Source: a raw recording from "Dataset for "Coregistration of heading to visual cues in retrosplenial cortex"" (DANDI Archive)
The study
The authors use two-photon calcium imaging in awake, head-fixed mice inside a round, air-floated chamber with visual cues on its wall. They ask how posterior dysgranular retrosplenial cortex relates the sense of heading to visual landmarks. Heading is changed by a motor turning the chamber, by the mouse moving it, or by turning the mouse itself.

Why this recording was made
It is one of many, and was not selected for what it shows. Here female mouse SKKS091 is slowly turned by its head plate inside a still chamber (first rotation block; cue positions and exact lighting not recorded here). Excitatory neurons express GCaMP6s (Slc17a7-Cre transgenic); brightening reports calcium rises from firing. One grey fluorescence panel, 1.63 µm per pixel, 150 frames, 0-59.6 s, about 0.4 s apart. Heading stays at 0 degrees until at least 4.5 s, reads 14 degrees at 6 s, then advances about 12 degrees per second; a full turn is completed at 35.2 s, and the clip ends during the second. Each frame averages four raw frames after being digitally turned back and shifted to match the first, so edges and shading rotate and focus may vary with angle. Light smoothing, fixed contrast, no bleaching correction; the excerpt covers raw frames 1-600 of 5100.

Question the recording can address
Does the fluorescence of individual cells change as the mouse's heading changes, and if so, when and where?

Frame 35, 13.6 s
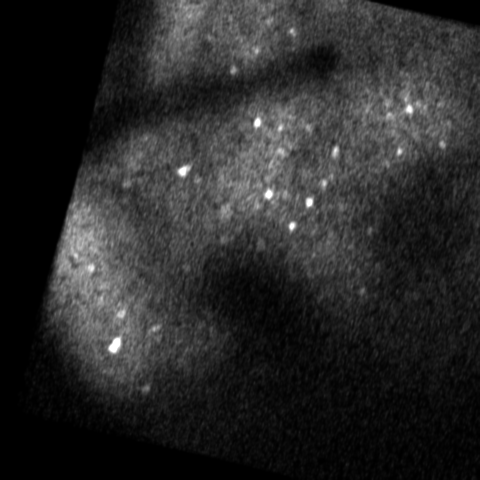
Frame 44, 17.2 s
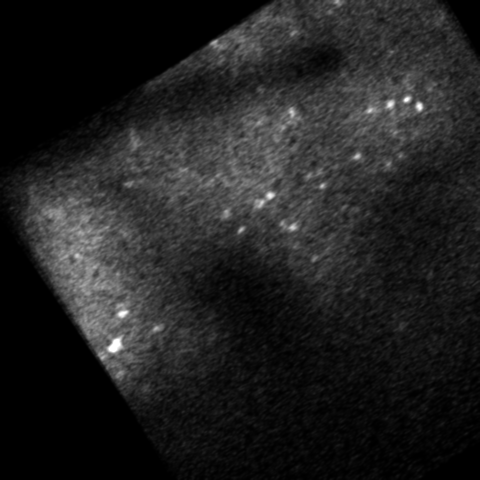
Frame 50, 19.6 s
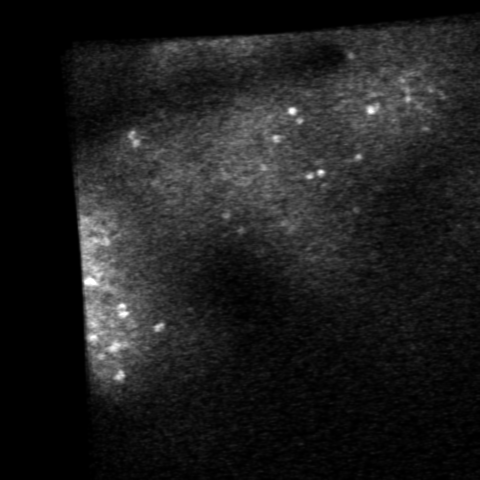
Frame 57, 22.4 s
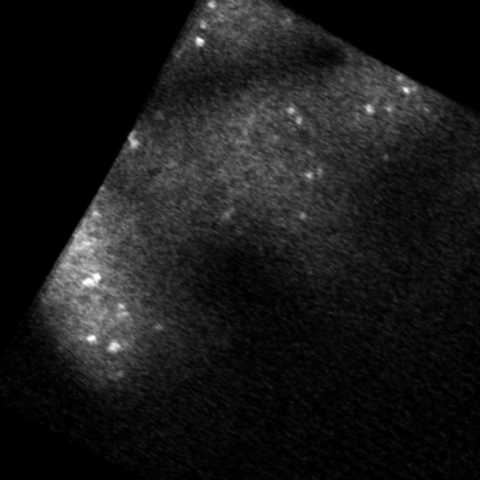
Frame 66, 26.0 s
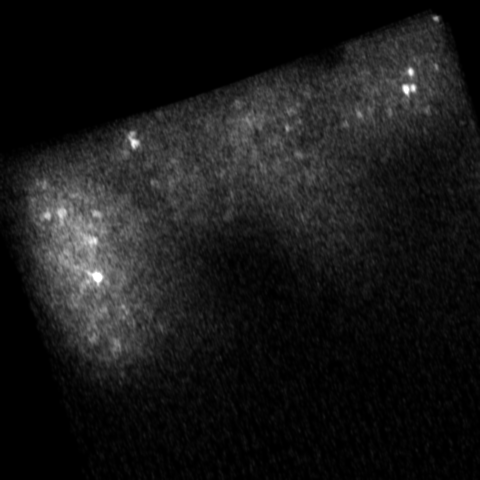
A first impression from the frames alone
Neighbouring far-patch neurons break the depth mirror in opposite directions. Seen: at 13.6-15.2 s the lower cell is saturated and the inner-side neighbour is faint. At 37.2-38.8 s the neighbour is the brightest cell of the patch and the lower one is not clearly visible. Middle and row cells shared by the two periods suggest similar depth there. Inference: one depth error should change both cells in a coherent way, so opposite changes favour a real difference in calcium between about 105-124 degrees on the first turn and 24-43 on the second. The summary flags only the lower cell. A local tilt could still exchange two somata at different depths, and elapsed time is confounded with heading.

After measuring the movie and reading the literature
Two neurons seem to swap brightness; focus moved
Two neighbouring brain cells seem to trade brightness while a mouse is turned, but the microscope was probably not looking at the same depth in the two periods, so the swap is not good evidence that their activity changed in opposite directions.

The cause of this swap cannot be settled here. There is no z-stack, no repeat of the same depth, and no depth-matched visit to the same heading. What is seen is one exchange in one pair of cells.

In retrosplenial cortex of a mouse turned by its head plate, two neighbours in the far left patch appear to change places. The lower cell goes from a contrast of 1.7-1.8 to 0.7-0.9 while the inner one goes from 0.4-0.6 to 1.3-1.5. They keep their positions, and the lower cell stays dimly detectable.

The first reader took this as real calcium change because other cells looked shared. Mostly they do not coincide: 12-33% match. That is not decisive, since overlap at fixed focus also falls as low as 12% through activity alone. Texture with the two cells masked is better evidence. Against frames 92 and 95 it correlates 0.31-0.43, below both fixed focus (medians 0.63-0.71, minimum 0.49) and large heading gaps elsewhere in this movie (medians 0.51-0.55, minimum 0.47). Frame 98, at 0.47-0.53, is only slightly worse than the best match, 0.54-0.57 at 101. Turning angle may explain some of that difference.

The early saturated period pairs best with 99-101 in 47 of 63 comparisons (nine early frames, seven overlapping boxes). There the inner cell is similar in both passes (0.4-0.8 and 0.7), so its half of the exchange mostly disappears. The inner cell also falls from 1.28 to 0.46 within one 0.4-s frame and recovers to 1.00 two frames later, which looks more like motion than calcium decay (inference).

Against this, 12 of 63 comparisons choose 92-98, from the upper half and a medial box, and the exchange then survives. The central region is also divided: 1 of 3 sampled frames chose 101. The patch is evidently tilted. I put depth or tilt as the main cause at about 60%, and real opposite change at 15-20%.

The lower cell is about half as bright at the 99-101 matches (1.7-1.9 against 0.8), and the early value is clipped. That could be less calcium or an incomplete match.

Averaging four raw frames cannot itself create a swap lasting seconds. Imaging one plane while the head turns can, de-rotation does not correct depth, and display clipping hides peaks. The excerpt, 600 of 5100 frames, covers under two turns, so repetition is untested.

The nearest known work opened is PMC7318612, on axial motion mimicking activity. The source paper relies on repeated turns. Neighbours also often trade brightness at fixed focus (347 of 470 bright pairs, loose test). The observation stands; the reader's argument for it does not. Nothing new remains beyond one dimmer cell. A z-stack or later turns at matched depth would decide.

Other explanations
1) Real opposite calcium changes in both cells, about 15-20%. For: the upper half pairs early 39-41 with late 97 (0.59-0.61) and a weak medial box (0.33-0.41) pairs 36-42 with 95-96; under those pairings the exchange survives (lower 1.8 and 0.9, inner 0.4-0.8 and 1.3-1.5). Frames 96-98 are nearly as well matched as 99-101. Against: boxes on the pair itself choose 99-101. 2) Calcium fall in the lower cell only, about 50%, compatible with the best explanation. For: dimmer at every match, late maximum 0.91 (3-frame mean) against a clipped 1.87. Against: matches are only 0.5-0.6 and the patch is tilted. 3) Local tilt exchanging two somata: upper and lower halves disagree by about 3 frames; part of the best explanation. 4) Heading tuning: not testable; at the other turn's matching headings contrasts are 0.66/0.06 (f18-21) and 0.15/0.05 (f110-116), at a different depth. 5) Bleaching: unlikely, the inner cell rises and the paper states below 1% per min. 6) Edge clipping: unlikely, both somata are in the field in 34-42 and 92-98.

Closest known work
PMC7318612 (opened in passages) is nearest: axial motion makes structures brighten and dim as they leave focus, and correcting it changed apparent correlation with running. Same kind of artefact; differs in being a few micrometres, synaptic boutons and V1. It notes somata are less sensitive to small shifts. PMC10082791 (opened in passages): the source; heading-tuned neurons from repeated turns, not one pair. PMC8823706 (opened in passages): passive rotation drives RSP units, recorded electrically, so no focus confound. PMC10932540 (abstract only): RSC head-direction cells by tetrodes. Left as new: nothing beyond this one example.

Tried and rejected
Cell overlap as proof of depth change: demoted, because the fixed-focus control reaches 12% too. Even in the still period only 1 of 3 detections recurs between frames 1-4 and 12-15. Texture loss as a pure depth measure: qualified, because it also falls with heading gap in frames 119 on. Single whole-patch match: not sufficient, the halves disagree. Same-heading comparison: unusable, plane differs. Heading-to-depth test in rec_16005677: low correlations everywhere (best 0.20-0.44), not used. Reciprocal base rate 71%, 75% and 74% at thresholds 0.35, 0.6, 0.8, loose criteria. Searches found no report of this pair.

